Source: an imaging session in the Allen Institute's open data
# A slow seesaw among inhibitory neurons tracks the age of an unchanging image

A mouse runs in front of a striped pattern that stays the same for ten seconds or so. Neither the picture nor the running changes much, yet inhibition in its visual cortex changes hands. A small group of inhibitory neurons, strongly active while the pattern is new, fades out. A group five times larger climbs until its signal has doubled. When the stripes turn, the two swap back and the process starts again.

This seesaw involved nearly half of the inhibitory cells recorded in this session. It appeared in an animal that had barely begun to learn its task, and it shrank to a fraction of its size when the animal sat still. In this mouse, the effect of running on inhibitory neurons depended on how long the image had been on the screen.

## The circuit and the experiment

Inhibitory neurons in primary visual cortex belong to several families. Parvalbumin (PV) cells inhibit the bodies of excitatory neurons, and somatostatin (SST) cells inhibit their dendrites. Cells containing vasoactive intestinal peptide (VIP) mainly inhibit SST cells, which inhibit them in return. Layer 1, at the surface, holds further types. Other work shows that SST cells favour high contrast, whereas VIP cells favour low contrast and are suppressed by strong gratings (Millman et al., 2020, eLife).

Here a four-month-old male mouse expressed the calcium indicator jGCaMP8s in inhibitory neurons of every family. The recording covers 564 cells for one hour, at eight depths from 50 to 312 µm beneath a patch 400 µm wide. It does not reveal any cell's family, so all such assignments below are guesses. Activity is given as the percentage rise of fluorescence above baseline (ΔF/F), and differences as percentage points. The glow of surrounding axons and dendrites, the neuropil, has been subtracted unless stated otherwise.

The mouse was in an early stage of training on a change-detection task. A stationary grating stayed on the screen and turned by 90° every 7 to 37 seconds (median 9.6), 308 times in all. A lick within a second earned water, and 22 turns came with free water. The mouse licked in time after only 13% of the other turns, against 9% of the 54 sham turns, when nothing changed (p = 0.51). Yet it was not indifferent. When standing still, it began licking 0.5 to 1.5 seconds after 29% of turns, against 12% of comparable moments without one. This slow response came mostly in the second half hour and may be an early sign of learning.

The mouse ran for a third of the hour, and almost none of its 1,437 licks came while running. The long runs therefore show the circuit almost free of licking and reward.

The standard responses were present. A turn briefly excited 65% of cells and suppressed 11%, and the population signal rose within about a tenth of a second. Running tripled mean activity, from 11% to 34%.

## Climbers and faders

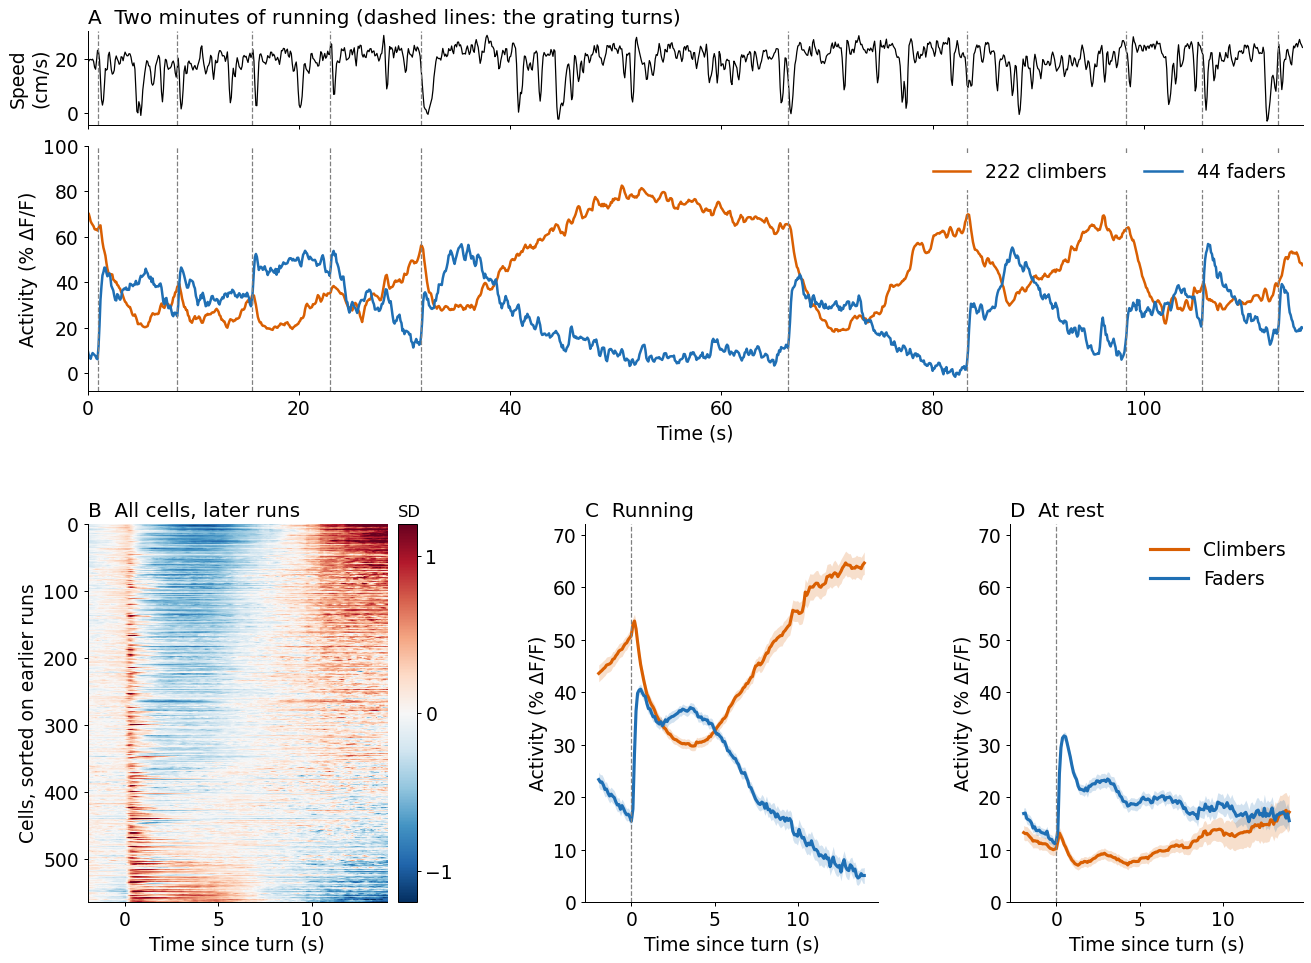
*A: the two groups during running. B: each cell's time course in the later runs, ordered by its behaviour in the earlier runs. C, D: averages with standard errors. Rest includes periods of licking.*

During running, 222 cells (39%) grew steadily more active between 3 and 15 seconds after a turn, even with speed taken into account. Call them climbers. Another 44 cells (8%), the faders, steadily declined. Each of these cells showed its trend separately in the earlier and the later runs, and no cell reliably switched direction. When activity was shifted in time against the stimulus, at most three cells passed the same test. The groups are the two ends of a continuum, and a cell's place along it was very stable (r = 0.90 between earlier and later runs).

A turn knocked the climbers down from 48% to 30%, with the low point at about 3.5 seconds. Much of that slow descent is probably lingering calcium, since their estimated firing fell to a third within a second. They then rose to 64% by 14 seconds, and levelled off in the few intervals that lasted much longer. Each climber had its own repeatable pace. Most were halfway back between 5.6 and 9.4 seconds, with a median of 7.4.

The faders did the reverse. They jumped from 18% to about 40%, stayed high for four seconds, and sank to 5% by 14 seconds. Nearly all the faders and 95% of the climbers kept their direction under each of the four gratings. The population thus carried the age of the picture. A readout fitted to one set of runs estimated the time since the last turn in the other with a median error of 1.0 second, against 2.1 seconds for a constant guess.

A ramp that ends at a stimulus can look like anticipation, and VIP cells in trained mice do ramp up before expected images (Garrett et al., 2020, eLife). But this mouse was not licking as it ran, and the climb continued past the time when most turns arrived. Slow adaptation is the simpler explanation. During ten seconds of a drifting grating, VIP and PV cells are known to grow more active, while SST cells split into declining and growing sets (Heintz et al., 2022, Nature Communications). This session shows a similar division with a motionless image, in cells recorded side by side.

## The mouse brakes at a turn, but the image does the resetting

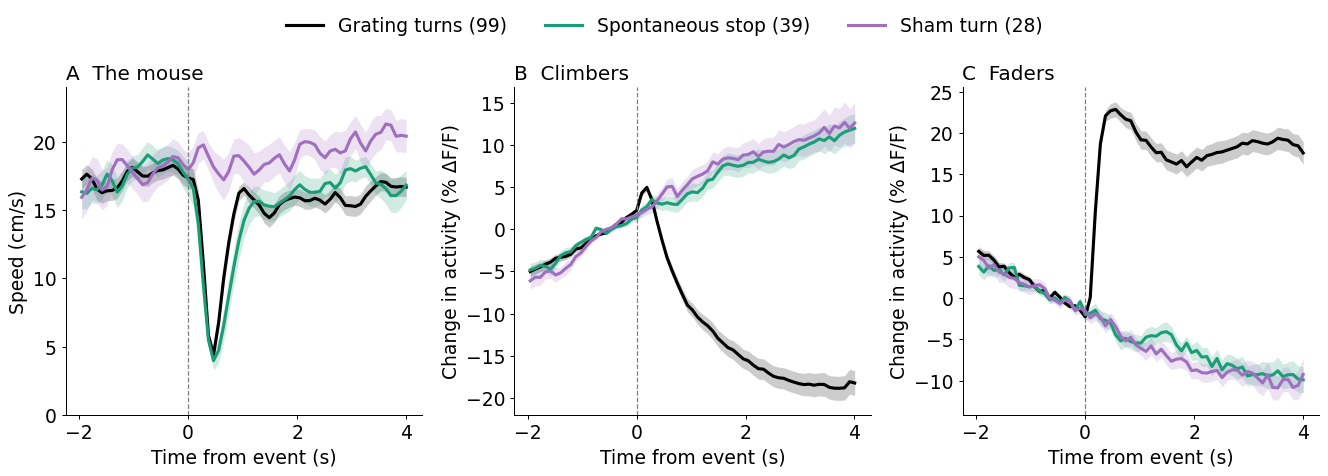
*Speed and activity around real turns, spontaneous stops and sham turns during sustained running.*

Although it did not lick, the running mouse plainly saw the turns. On average it began to slow after about 0.15 seconds, dropped from 17 to 4 cm/s by 0.4 seconds, and was nearly back to speed after one second. Its speed was at least halved after 61 of 110 turns, against 2 of 29 sham turns. The braking did not weaken over the hour. It may be a simple orienting pause, since none of these turns drew a lick in time to earn water.

Braking could have explained the seesaw, because so many inhibitory cells follow locomotion. The mouse supplied the control itself, by making 39 spontaneous stops of almost the same depth and length in front of an unchanged grating. Two to four seconds after a real turn, climbers had lost 17.5 points, and they fell on 93 of 99 occasions. After a spontaneous stop they had gained 10 points, much as they did after a sham turn (11 points). Faders likewise carried on fading. The reset was also full-sized on the 42 turns after which the mouse was soon running at least as fast as before. The trigger is therefore the new image, though it could act partly through a change in gaze or arousal.

The reset wiped out most of the past. Climbers stood at 59% at the end of a grating that had lasted over 12 seconds, and at 42% after one that had lasted under 9. About six seconds into the next grating they stood at 37% in both cases. Faders jumped slightly further after a long wait (17 against 15 points), but the brief response of the whole population did not change (about 5 points either way). Each new image seems to start the slow process afresh.

## Running favours different cells for new and old images

At rest the seesaw was small. Over the same stretch in which running climbers rose by 34 points, resting climbers rose by 9 at most. Faders still answered the turn, but then lost only about 6 points. Fidgeting without running also raised both groups and gave a modest swing, so general arousal may be the real factor. No pupil measurement was available to settle that.

As a result, the effect of running changed with the age of the image. Two to five seconds after a turn, running doubled the faders' activity, from 17% during lick-free rest to 35%, and 39 of the 44 were higher. After eleven seconds the boost had gone, and faders averaged 10% or less whether the mouse ran or rested without licking. For climbers the boost grew instead, from 24 points with a new image to 53 with an old one. How completely the faders lose their boost is less certain than the trend: without neuropil subtraction it shrinks by only about a third.

Other work suggests a mechanism. In darkness, locomotion activates VIP cells and mildly suppresses SST cells, but in front of a large stimulus it increases SST responses (Dipoppa et al., 2018, Neuron). The parallel is imperfect, because in that study running also raised SST activity in front of a blank grey screen. Still, a plausible guess is that while visual drive is fresh, running amplifies SST-like faders, which hold the climbers down. As the drive adapts, the climbers escape and suppress the faders. If so, inhibition on the dendrites of excitatory cells would relax when a moving animal sees nothing new, perhaps making faint signals easier to detect.

## Faders below layer 1 trade off against the climbers

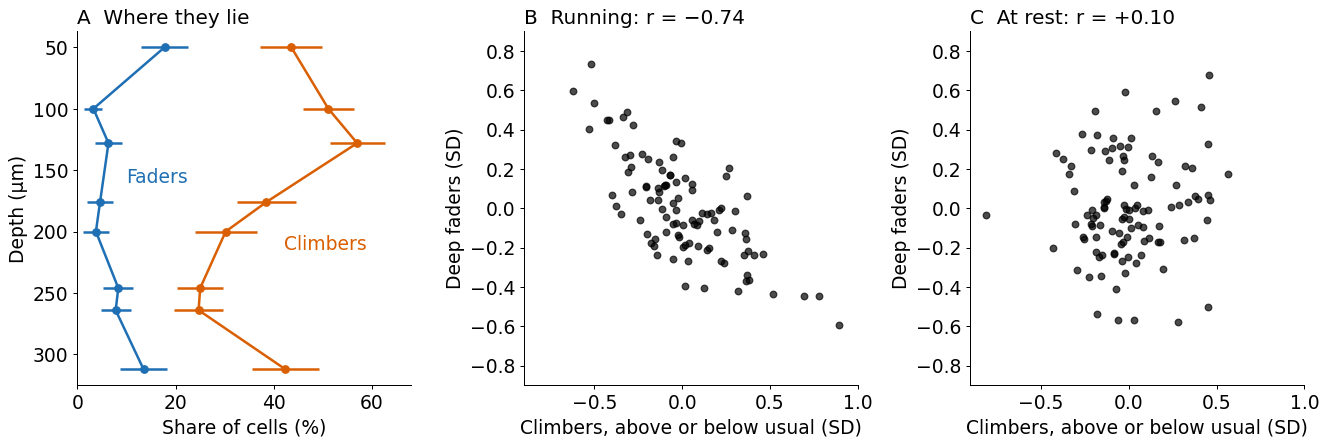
*A: the share of each group by depth. B, C: each dot is one grating presentation, 3 to 6.5 seconds after the turn, with the effects of speed and grating identity removed. Deep faders lie at 176 µm or below. SD is the standard deviation of a cell's activity.*

Climbers were most common in upper layer 2/3. They made up 54% of cells at 100–128 µm and 25% at 246–264 µm, rising again to 42% in the deepest plane. Faders were a small minority everywhere: 18% of cells at 50 µm, in layer 1, and 3% to 13% in the planes below.

Two groups could have opposite average time courses without interacting at all. True rivals should also trade off from one presentation to the next, and the 25 faders at 176 µm or deeper did. When climbers were unusually high during running, these faders were unusually low (r = −0.74 over 99 presentations). The relation held in both the earlier and later runs, and after allowing for the previous grating. The few faders at 100–128 µm showed it too (r about −0.5).

At rest the trade-off was no longer visible (r = +0.10), although nearly all cells then rose and fell together, which could hide it. Without neuropil subtraction the deep faders' values were more positive, −0.40 in running and +0.57 at rest, but the contrast between states remained.

The 11 faders in layer 1 behaved differently. Their average time course was similar, but their fluctuations went, if anything, weakly with the climbers (r = +0.29). Fading may have more than one cause.

Mutual inhibition between VIP cells and SST cells below layer 1 would produce this pattern. So would a shared input that pushes the two groups in opposite directions, and correlations cannot separate the two accounts. The climbers are also too numerous and too widely spread to be safely called VIP cells. Thirty-nine percent of them gave a brief positive response to a turn before falling, and they may well include PV and layer 1 types.

## Inhibitory cells distinguish gratings with the same orientation

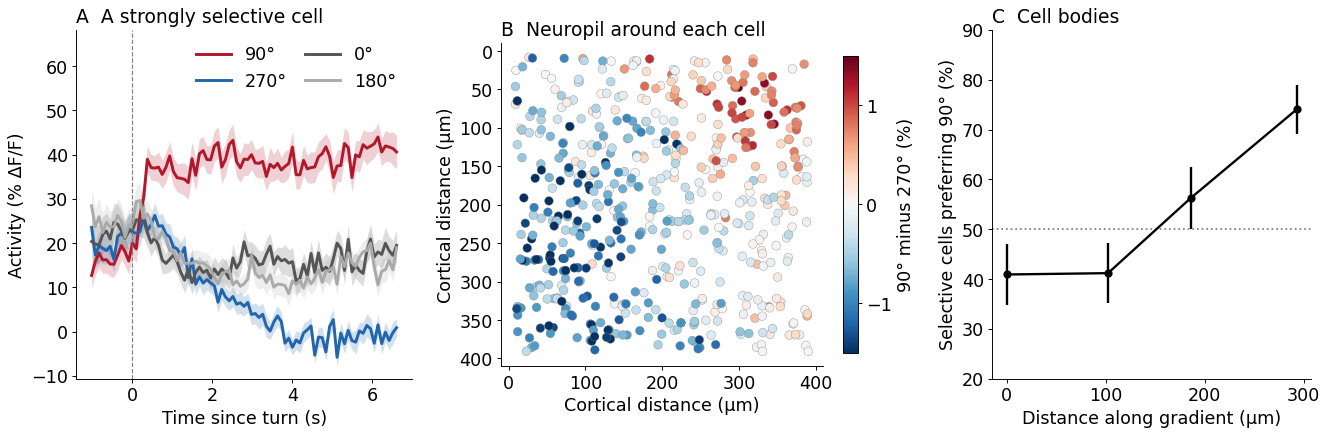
*A: one cell at 264 µm. B: preference for the 90° or 270° grating in the neuropil, with all depths overlaid. C: the same trend among cell bodies.*

The four gratings were set at 0°, 90°, 180° and 270°. A half-turn leaves stripes at the same orientation, so a cell that cares only about orientation should treat 90° and 270° alike. Yet 372 cells (66%) distinguished the members of at least one such pair in their sustained activity, where shuffled labels typically gave none. Of these, 275 separated 90° from 270° and 186 separated 0° from 180°. The differences were usually modest, but about as large as those between perpendicular gratings, which 324 cells distinguished.

The likely reason is that a half-turn moves the light and dark bars to different places, although the displayed images were not available to confirm it. The layout in the cortex fits this. Preference for 90° over 270° changed smoothly across the neuropil (r = 0.76 with position). Among selective cell bodies, the share preferring 90° rose from 41% to 74% over about 300 µm. That trend was much noisier (r = 0.23), and leftover neuropil signal could contribute to it. The 0° and 180° pair gave a weaker gradient (r = 0.44 in the neuropil, 0.12 in cell bodies), and cell bodies showed none for orientation itself (r = 0.05). Because neighbouring bits of cortex view neighbouring bits of the screen, the gradient may be an imprint of the bars on the cortical map.

This information did not fade. Ten seconds after a turn, the population identified which of the four gratings was showing on 94% of held-out presentations, the same as at six seconds. That counts against the simplest adaptation story, in which the cortex just stops seeing a stationary image. The previous grating left a trace that fell to a third of its strength by one to two seconds and to 5% or less by six. The trace kept its original sign, so slow calcium clearance could explain it, and there was no sign of a negative afterimage.

## Before a lick, the circuit seems to report movement

In 93 bouts of licking that began well away from any turn or reward, inhibitory activity started to rise about 0.4 seconds before the tongue touched the spout. In the following second 87% of cells were elevated, by 9 points on average across the population. Climbers and faders rose together.

This early rise is unlikely to be a specific plan to lick. The wheel began to twitch at about the same moment or slightly sooner. Thirty-seven fidgets without any licking produced an equally large rise, in a similar pattern across cells (r = 0.75). The probable source is a general movement or arousal signal broadcast to the cortex.

Nor did the cells predict success. In the stationary mouse, no cell distinguished 31 turns followed by a rewarded lick from 110 ignored turns, either beforehand or in the first 0.4 seconds. Differences appeared afterwards, as the mouse licked and drank. With so few successes, about half of them probably luck, a weak signal could have been missed.

## A few unusual cells

One fader at 264 µm showed the seesaw in extreme form. During running it averaged 160% one second after a turn and 23% at fourteen seconds. It was nearly silent in the short grating-free periods before and after the task, as expected of a cell that needs a large, fresh pattern.

At least three cells, between 200 and 312 µm, preferred having no grating at all. In both grating-free periods they were more active than in 99% of equally long stretches of the task. One averaged 105% and 86% in those periods, against 25% during the task. They may be cells that contrast suppresses, though two periods of about 20 seconds are thin evidence.

One layer 1 cell stayed quiet for about 99% of the hour, largely ignoring turns and long runs. It produced four large bursts lasting 3 to 11 seconds and reaching 150–240%, all with the wheel nearly still. The largest began two seconds after the last grating disappeared. What drives it is unknown.

The three cells that seemed most dramatically silenced by running were an illusion. They lay at the edge of the image and evidently slid out of view as the brain shifted, so all edge cells were left out. Such movement is an unlikely cause of the seesaw. Climbers and faders were intermingled, and spontaneous stops did not reset them. Nor does the neuropil explain it. The neuropil brightened as a grating aged, but nearly all climbers still rose when it was subtracted in full, and 39 of the 44 faders dimmed even before any subtraction.

## What remains open

These results come from one hour in one mouse, without recordings of excitatory cells or eye position. They show that, early in training, inhibitory neurons in visual cortex carry both the identity of a grating and its age, and that the age signal is strongest during running. That the seesaw is a contest between VIP and SST cells remains a hypothesis. It predicts that molecular labelling would find the faders below layer 1 rich in somatostatin, and that silencing them would release the climbers early.

